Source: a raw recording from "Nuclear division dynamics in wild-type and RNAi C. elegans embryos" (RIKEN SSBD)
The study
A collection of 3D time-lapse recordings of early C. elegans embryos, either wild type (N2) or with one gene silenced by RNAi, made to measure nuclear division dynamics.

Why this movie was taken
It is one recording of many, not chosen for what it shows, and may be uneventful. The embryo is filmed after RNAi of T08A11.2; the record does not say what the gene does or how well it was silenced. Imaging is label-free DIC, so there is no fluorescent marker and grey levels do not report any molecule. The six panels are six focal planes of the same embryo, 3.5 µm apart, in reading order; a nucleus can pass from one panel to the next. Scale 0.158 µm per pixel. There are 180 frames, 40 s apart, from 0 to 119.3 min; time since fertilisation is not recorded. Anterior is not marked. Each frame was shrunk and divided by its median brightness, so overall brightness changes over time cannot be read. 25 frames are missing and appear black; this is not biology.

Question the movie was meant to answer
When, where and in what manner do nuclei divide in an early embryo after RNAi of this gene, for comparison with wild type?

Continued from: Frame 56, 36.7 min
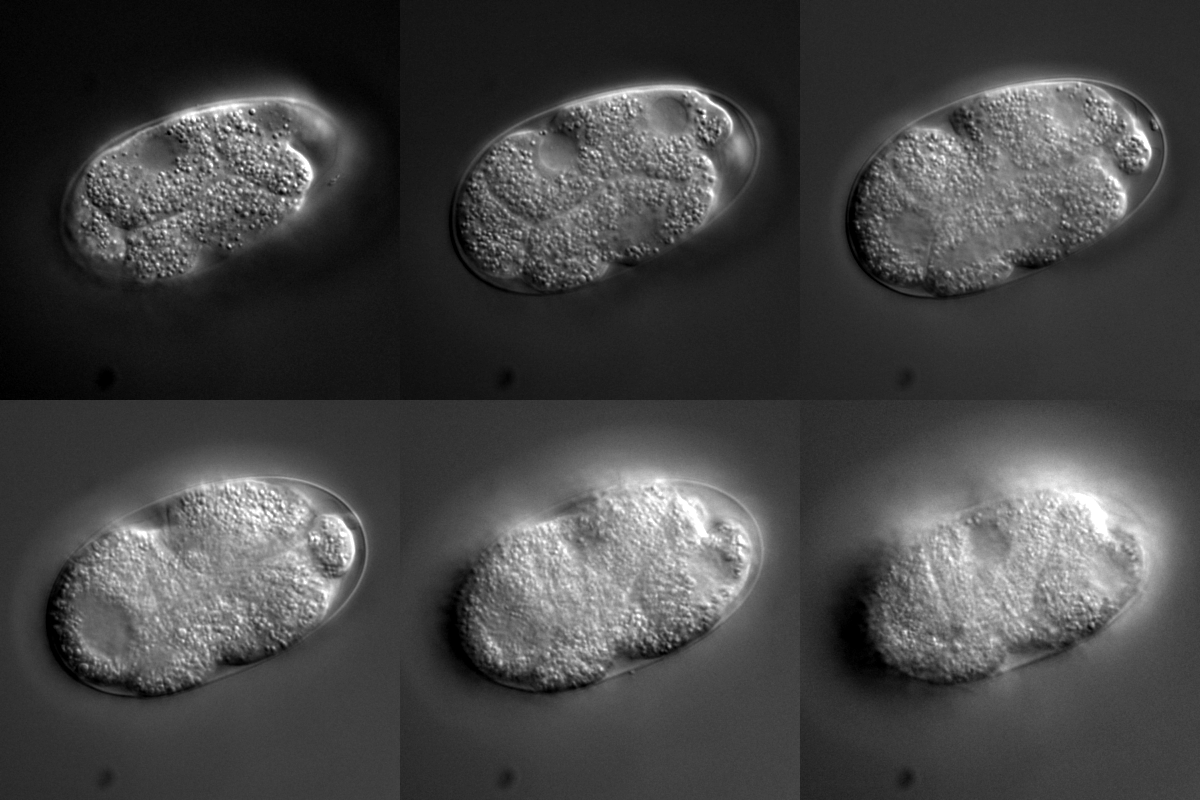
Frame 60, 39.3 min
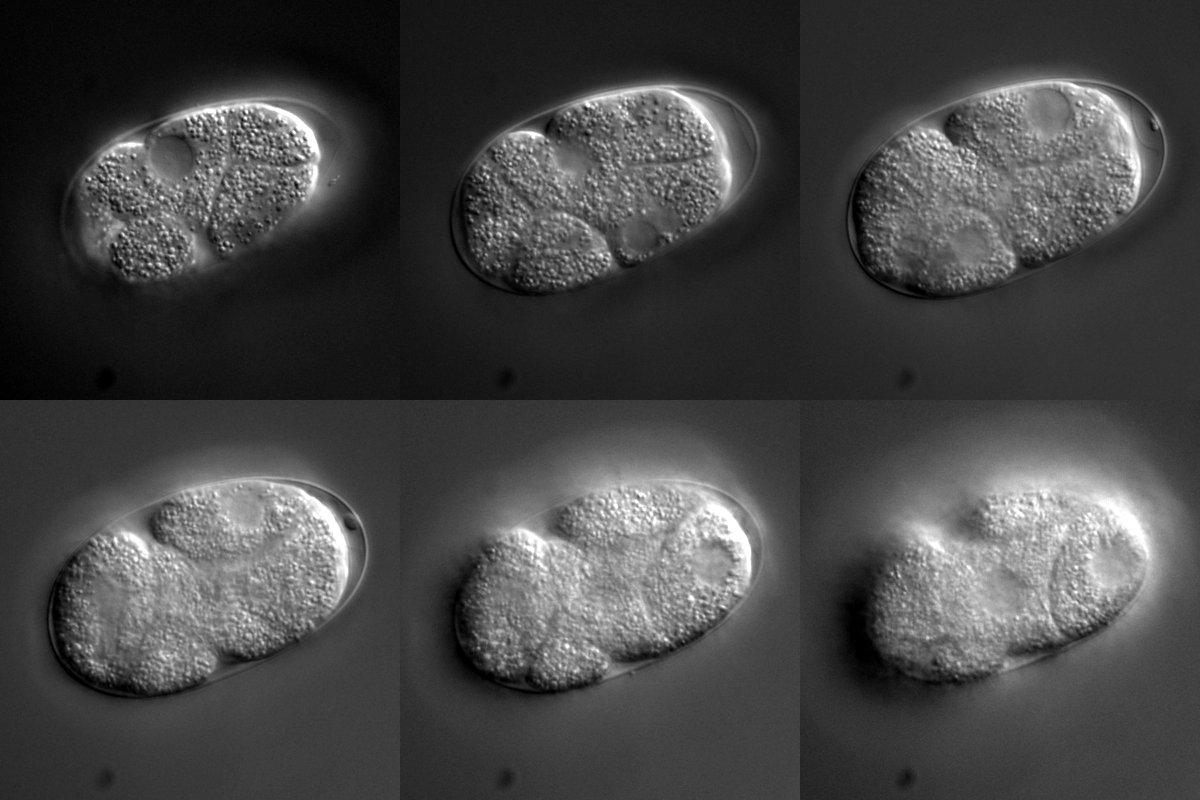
EMS completes cytokinesis, giving seven cells, while P2 appears to enter mitosis last. The ventral furrow deepens at 37.3 min, and by 38.7 min a boundary separates anterior MS from posterior E. Their nuclei reform quickly: by 39.3 min MS has a crisp disc near its ventral cortex, and E has one in the next plane. Both lie toward the new boundary rather than at the far spindle poles, so they have probably moved back as the spindle disassembled. E rounds up, pushing a dome into the cells above it.

P2's disc blurs and is replaced by a granule-poor zone elongated dorsoventrally by 38.7 min, suggesting envelope breakdown and probably spindle assembly. P2 bulges dorsally, deepening its cleft with the AB daughters, perhaps through mitotic rounding, but shows no clear furrow.

The AB daughters remain in interphase with clear nuclei. The anterior lobe is absorbed into a smooth front as cells there press together. P2's delay still fits the normal order.

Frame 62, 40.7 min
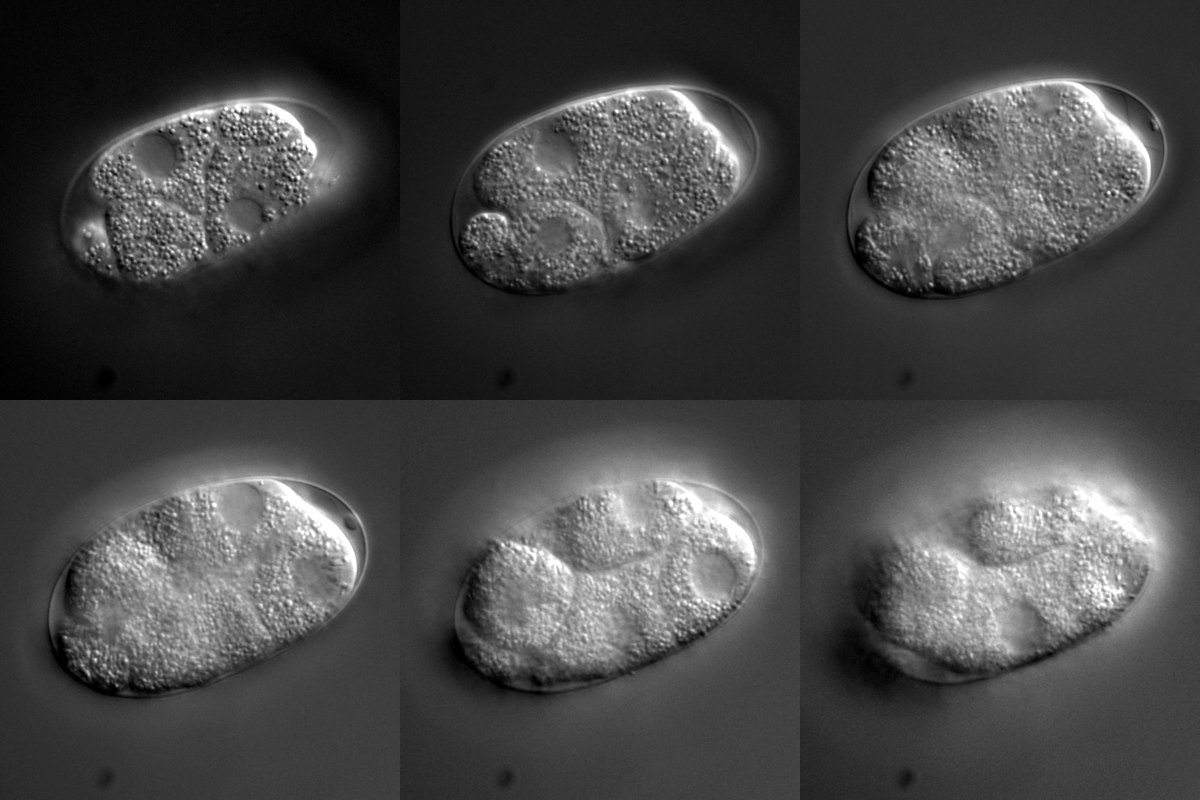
P2 divides while the whole embryo rolls about its long axis inside the eggshell. At 40.0 min a notch, probably the cleavage furrow, indents P2's free posterior surface. By 40.7 min a small rounded cell lies at the posterior-ventral end in the near planes, while a larger rounded cell fills the posterior end of the far planes. These are probably P3 and C, from an unequal split across the dorsoventral spindle inferred earlier. Neither has a crisp nucleus, so the envelopes are probably still reforming and closure of the ring is unconfirmed.

The nuclei of MS and E both come one plane nearer, a dorsal AB nucleus sinks deeper, and a far-side nucleus moves ventrally. This coordinated shift indicates rotation rather than separate migrations: the ventral side now turns toward the viewer. P2's elongation and changing contacts may supply the torque, with shell confinement helping. Eight cells and P2 dividing last still fit the normal order.

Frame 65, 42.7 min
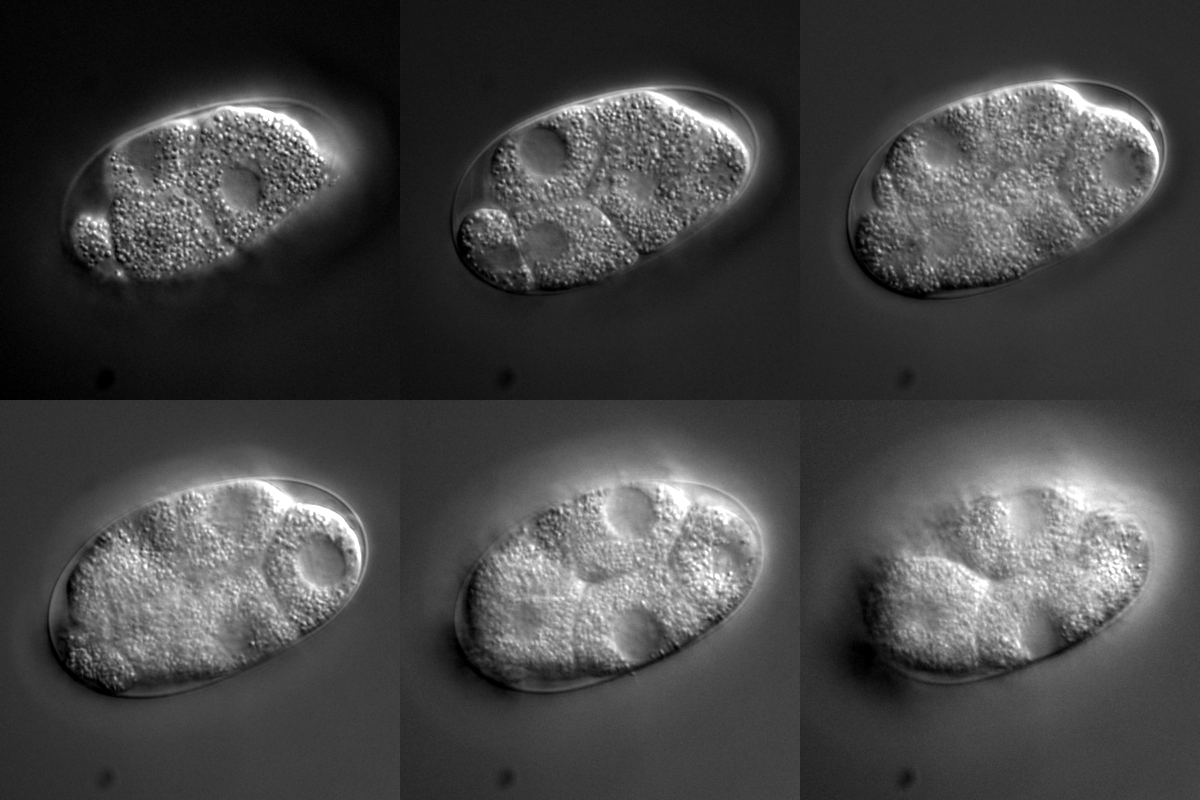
P2's daughters settle into interphase, completing the eight-cell stage, and the embryo's roll inside its shell slows. The small posterior cell, probably P3, becomes sharply bounded from E by 41.3 min, and by 42.7 min a smooth disc clears in it as its nuclear envelope probably reforms. Its larger sister, probably C, holds only a faint clear patch in the far planes, so its nucleus is less certain.

MS's nucleus swells, as expected from nuclear import, and moves from the ventral cortex toward mid-cell in the nearest plane. The posterior near-side AB nucleus and the dorsal one sink deeper, while the anterior AB nucleus and a far-ventral one rise toward the viewer. This circular pattern supports whole-embryo rotation, but the opposed sliding of the near and far sides drops from roughly 1.7 µm/min around P2's cleavage to about 0.5 µm/min. The roll thus peaks with P2's division and dies away after it, as expected if P2's shape change and shifting contacts drive much of it; slower cortical forces may carry the rest. E's nucleus also shifts toward P3.

The AB nuclei stay large and distinct, so the next AB mitoses have not visibly begun. No RNAi defect is evident.

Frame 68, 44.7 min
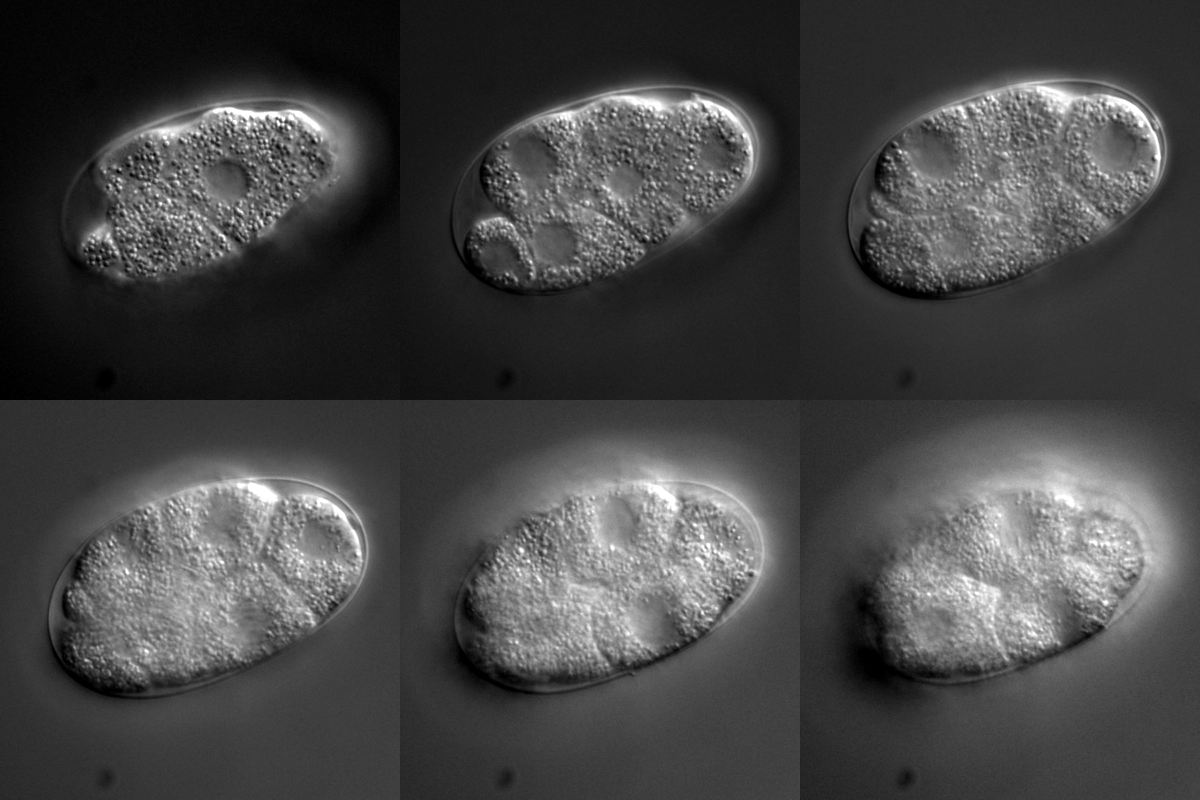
The eight-cell embryo stays in interphase, with the AB cells probably approaching their next mitosis, while the roll of the cell mass has almost stopped. No envelope breakdown or furrow is evident. P3's nucleus becomes a sharply outlined disc that occupies much of its small cell, consistent with a reformed envelope and continuing nuclear import. C's nucleus is still only a faint clear patch in the farthest plane.

The anterior AB nucleus comes about one plane nearer, becoming clearest in the third plane, and the far-ventral one also appears nearer. The posterior near-side AB nucleus sinks, showing as strongly in the third plane as in the second. These opposite movements extend the earlier rotation, but the near and far sides now slide past each other at only about 0.2 µm/min, roughly an eighth of the peak rate. With no cell dividing, slow settling of the new contacts is probably enough to explain this.

Some AB nuclei, notably the posterior near-side and dorsal ones, have softer edges. Early prophase could explain this, but so could their leaving focus. MS and E keep distinct nuclei, and no RNAi defect is evident.

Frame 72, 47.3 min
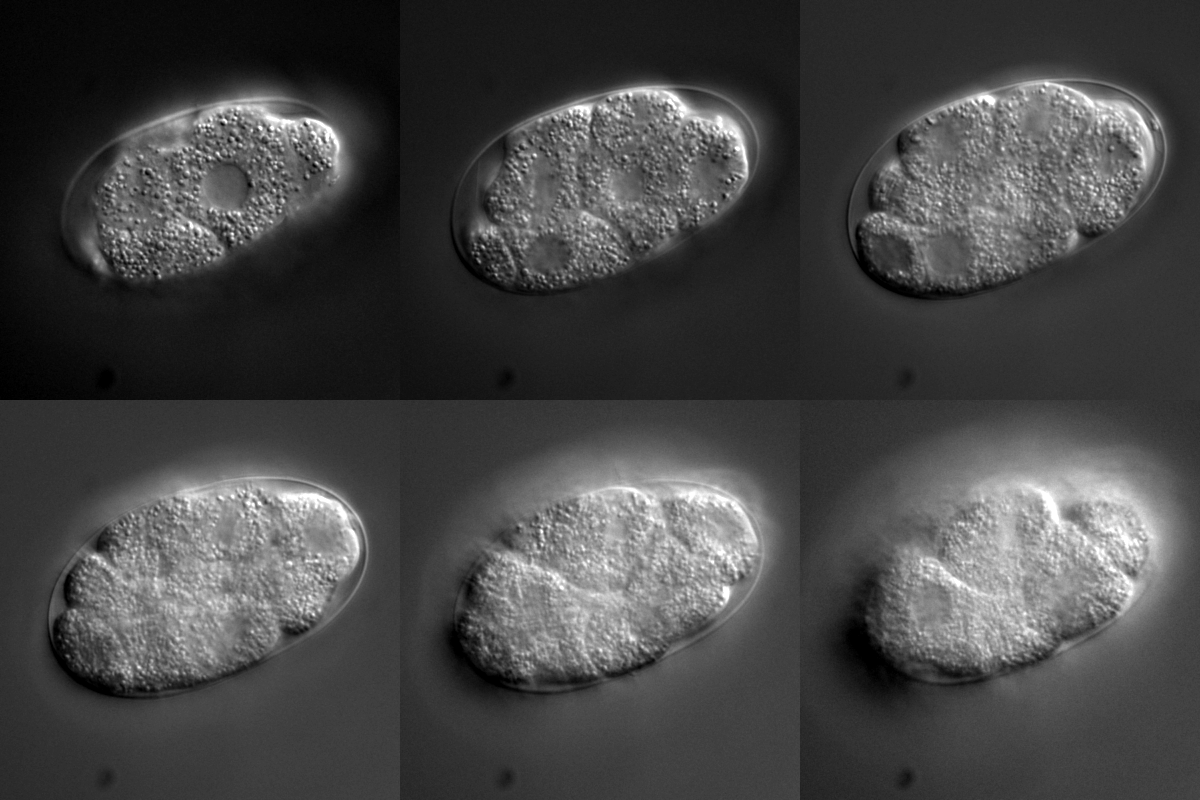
The AB cells enter mitosis together, while MS, E, P3 and C stay in interphase. The posterior near-side AB nucleus blurs at 45.3 min and becomes a granule-poor band elongated dorsoventrally by 46.7 min, so its envelope has probably broken down and a spindle has formed. The far dorsal and far-ventral AB discs fade by 46.0 min, and the anterior one about 40 s later. The softer edges at 44.7 min therefore probably did mark prophase.

The AB cells also round up, opening clefts at their free surfaces by 47.3 min. Rising actomyosin tension probably causes this, although some notches could be early furrows; no completed cleavage is clear.

The roll now reverses: from 45.3 to 47.3 min the near and far sides slide back, each by somewhat under 1 µm, about a third of the earlier turn. P3's nucleus sinks from the second plane to the third and E's is drawn deeper too, as a backward turn would carry them, but MS's stays nearest the viewer, so local movements add to it. The rounding AB cells probably push their neighbours and turn the cell mass back. AB dividing before MS and E is normal, with no evident RNAi defect.

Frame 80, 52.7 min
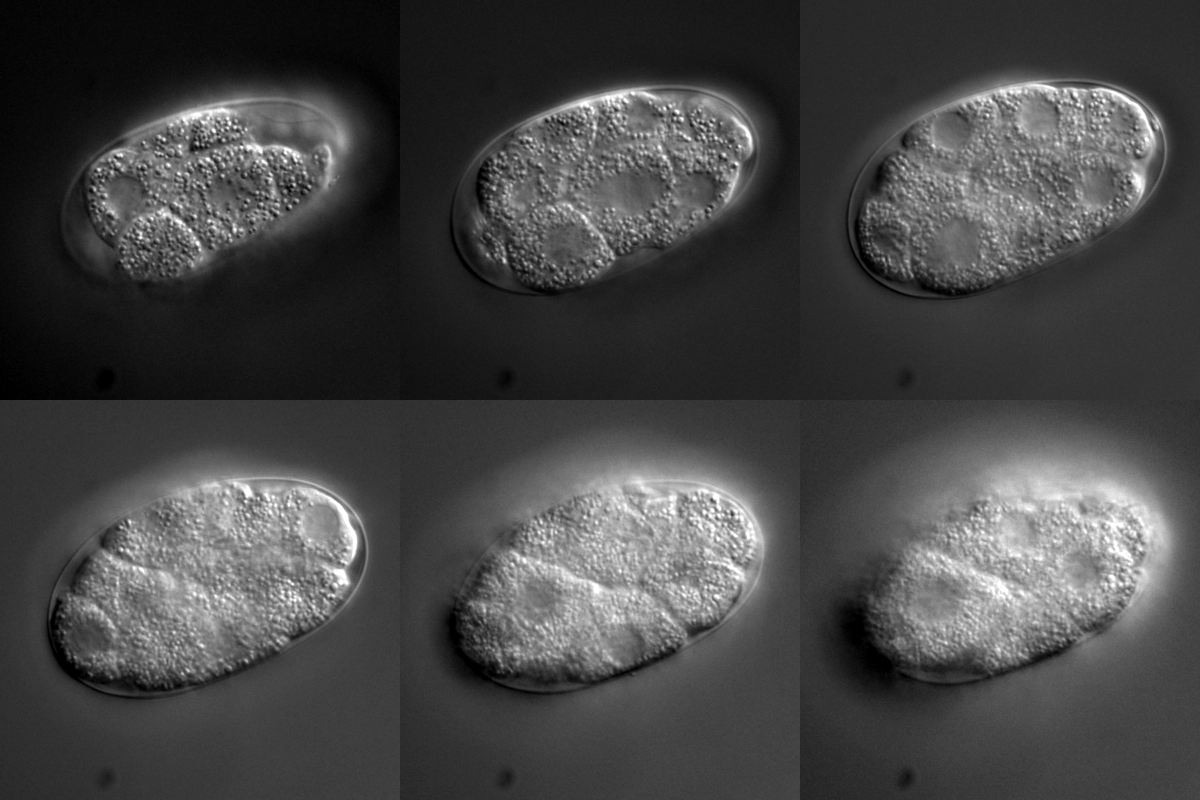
The AB lineage completes its third round of division, bringing the embryo to about twelve cells, and MS and E now enter mitosis. By 48.0 min new boundaries separate AB daughters where clefts stood at 47.3 min, so some of those clefts were probably early furrows rather than rounding alone. Small smooth nuclei reappear by 49.3–50.0 min and enlarge, and by 52.7 min about eight AB nuclei can be picked out across the stack. The posterior near-side pair lie ventral and dorsal, as expected from their mother's dorsoventral spindle.

MS's nucleus swells, then blurs and becomes a broad granule-poor zone elongated along the anterior–posterior axis by 52.7 min, suggesting envelope breakdown and spindle assembly. E's zone also enlarges and loses its rim, while E rounds up toward the viewer, probably through mitotic tension; P3's nucleus moves deeper, into the fourth plane. P3 and C keep nuclei, C's now clearer. Neither MS nor E shows a furrow. AB, then MS and E, remains the normal order, with no evident RNAi defect.

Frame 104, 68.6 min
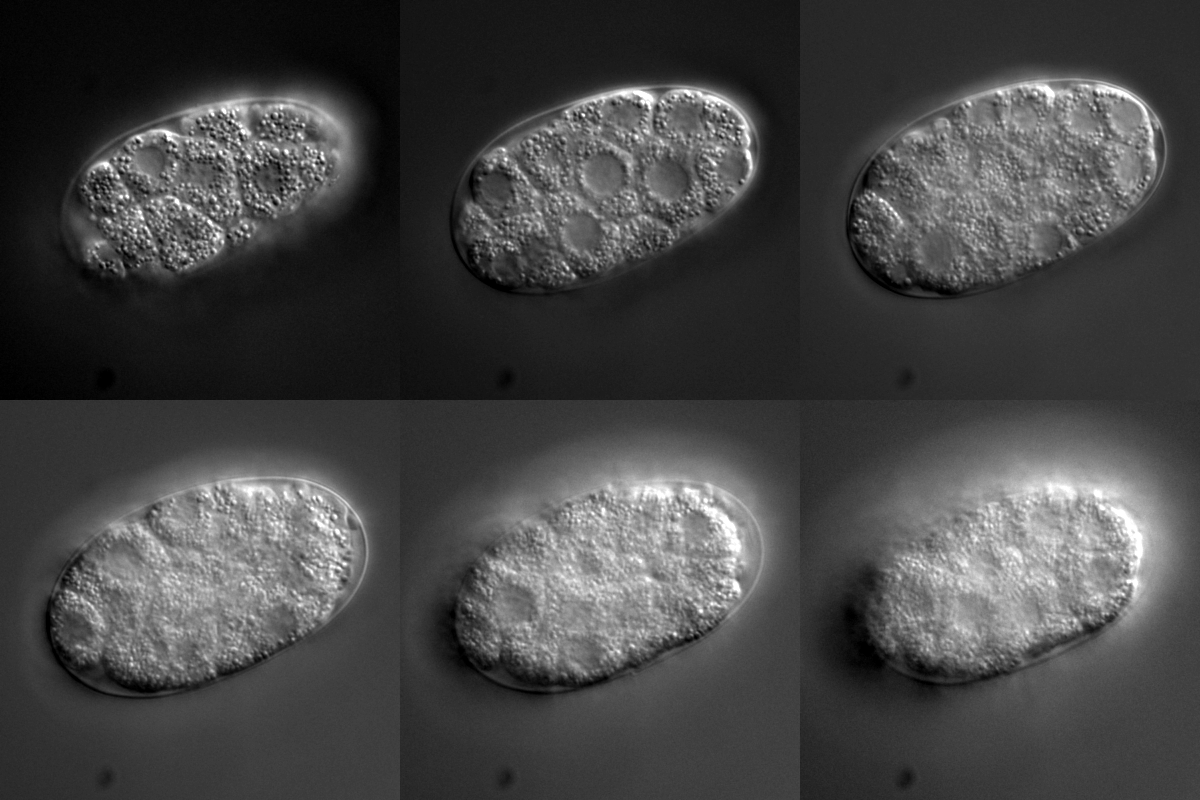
The founder cells MS, E and C divide, followed by the next AB round and then P3, bringing the embryo to probably 24 cells. MS is in anaphase by 54.0 min, and at 55.3 min a deep ventral cleft runs on into the new boundary between MSa and MSp. The cleft is therefore probably MS's cleavage furrow for the most part, with the rounded anterior E daughter along its posterior wall; it closes by 58.0 min as the daughters flatten together. Crisp sister nuclei then mark MSa and MSp along the anterior–posterior axis, and a boundary at 55.3–56.0 min splits E along the same axis. C keeps a large disc until 58.0 min, and a new boundary cuts its territory by 60.6 min.

The AB nuclei, still large at 60.6 min, mostly fade by 63.3 min. New boundaries follow by 66.0 min, and many smaller nuclei line the dorsal side by 68.6 min, about 16 minutes after the previous AB round. P3's nucleus stays large until about 63 min and fades by 64.7 min, while a small cell pushes toward the viewer at the posterior-ventral end. By 67.3 min one small nucleus lies in that cell and another in a rounder cell deeper down, so P3 has probably divided just after the AB cells, the normal order.

MS and E daughter nuclei have swollen in interphase. No clear E ingression or RNAi defect is visible.

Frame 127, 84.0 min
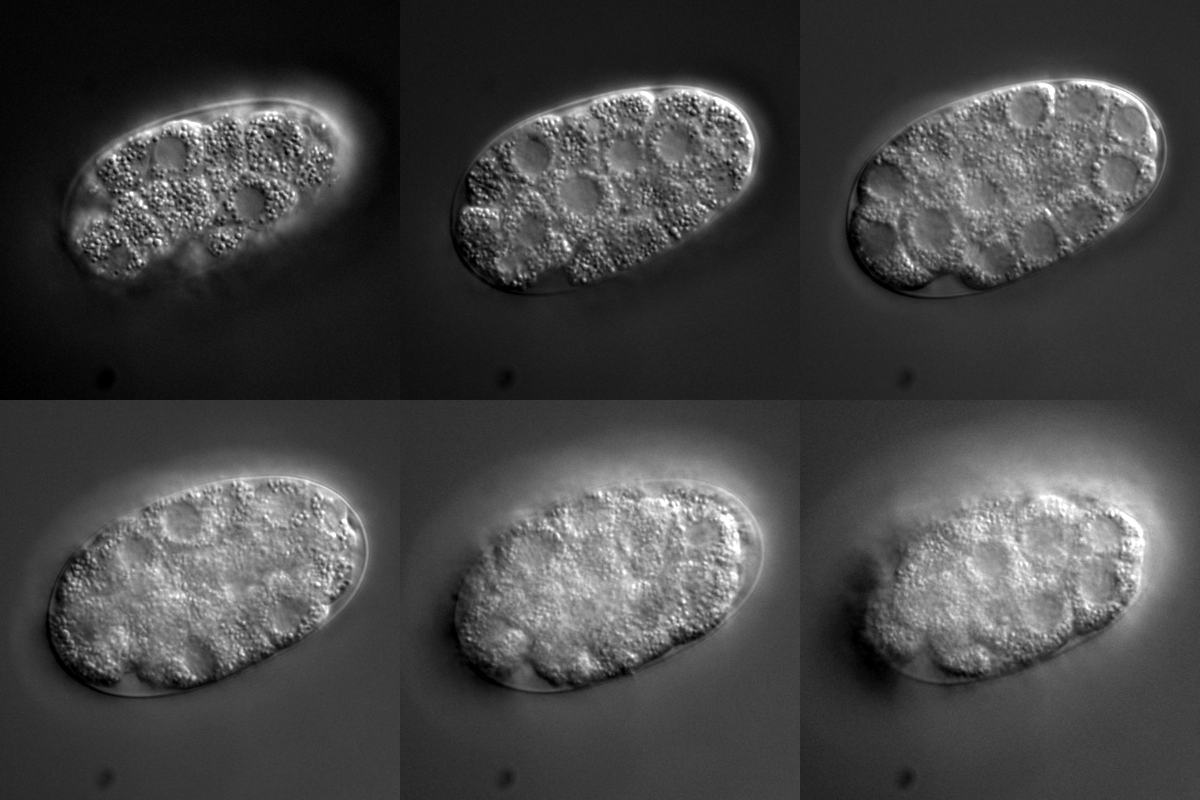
MSa and MSp divide, and probably the C daughters after them, while the two probable E daughters hold in interphase and may begin to move inward. The MS-daughter nuclei are still round at 71.3 min but give way to broad granule-poor zones by 74.0 min, suggesting envelope breakdown and spindle assembly. By 81.3 min a crisp nucleus lies in a smaller, near-side cell there, probably an MS granddaughter. Two large posterior nuclei on the far side, flanking the boundary left by C's division, fade together at about 82 min, some 24 minutes after C's own nucleus faded; they are probably the C daughters entering mitosis.

The near E nucleus instead remains intact throughout, shifts away from the ventral flank and, by 84.0 min, shows in the third plane as well as the second. In wild type, the E daughters gain a G2 phase (PMC9641140) and internalise from the 26-cell stage, accumulating apical myosin (PMC3583717); this drift fits onset, but closure over them is not established.

A cleft opens along the posterior-ventral flank by 74.0 min and narrows to a notch by 84.0 min, probably through cell rounding and shifting contacts. AB nuclei enlarge without a clear new mitotic round. The small near-side posterior cell, probably a P3 daughter, keeps its nucleus. No RNAi defect is evident.

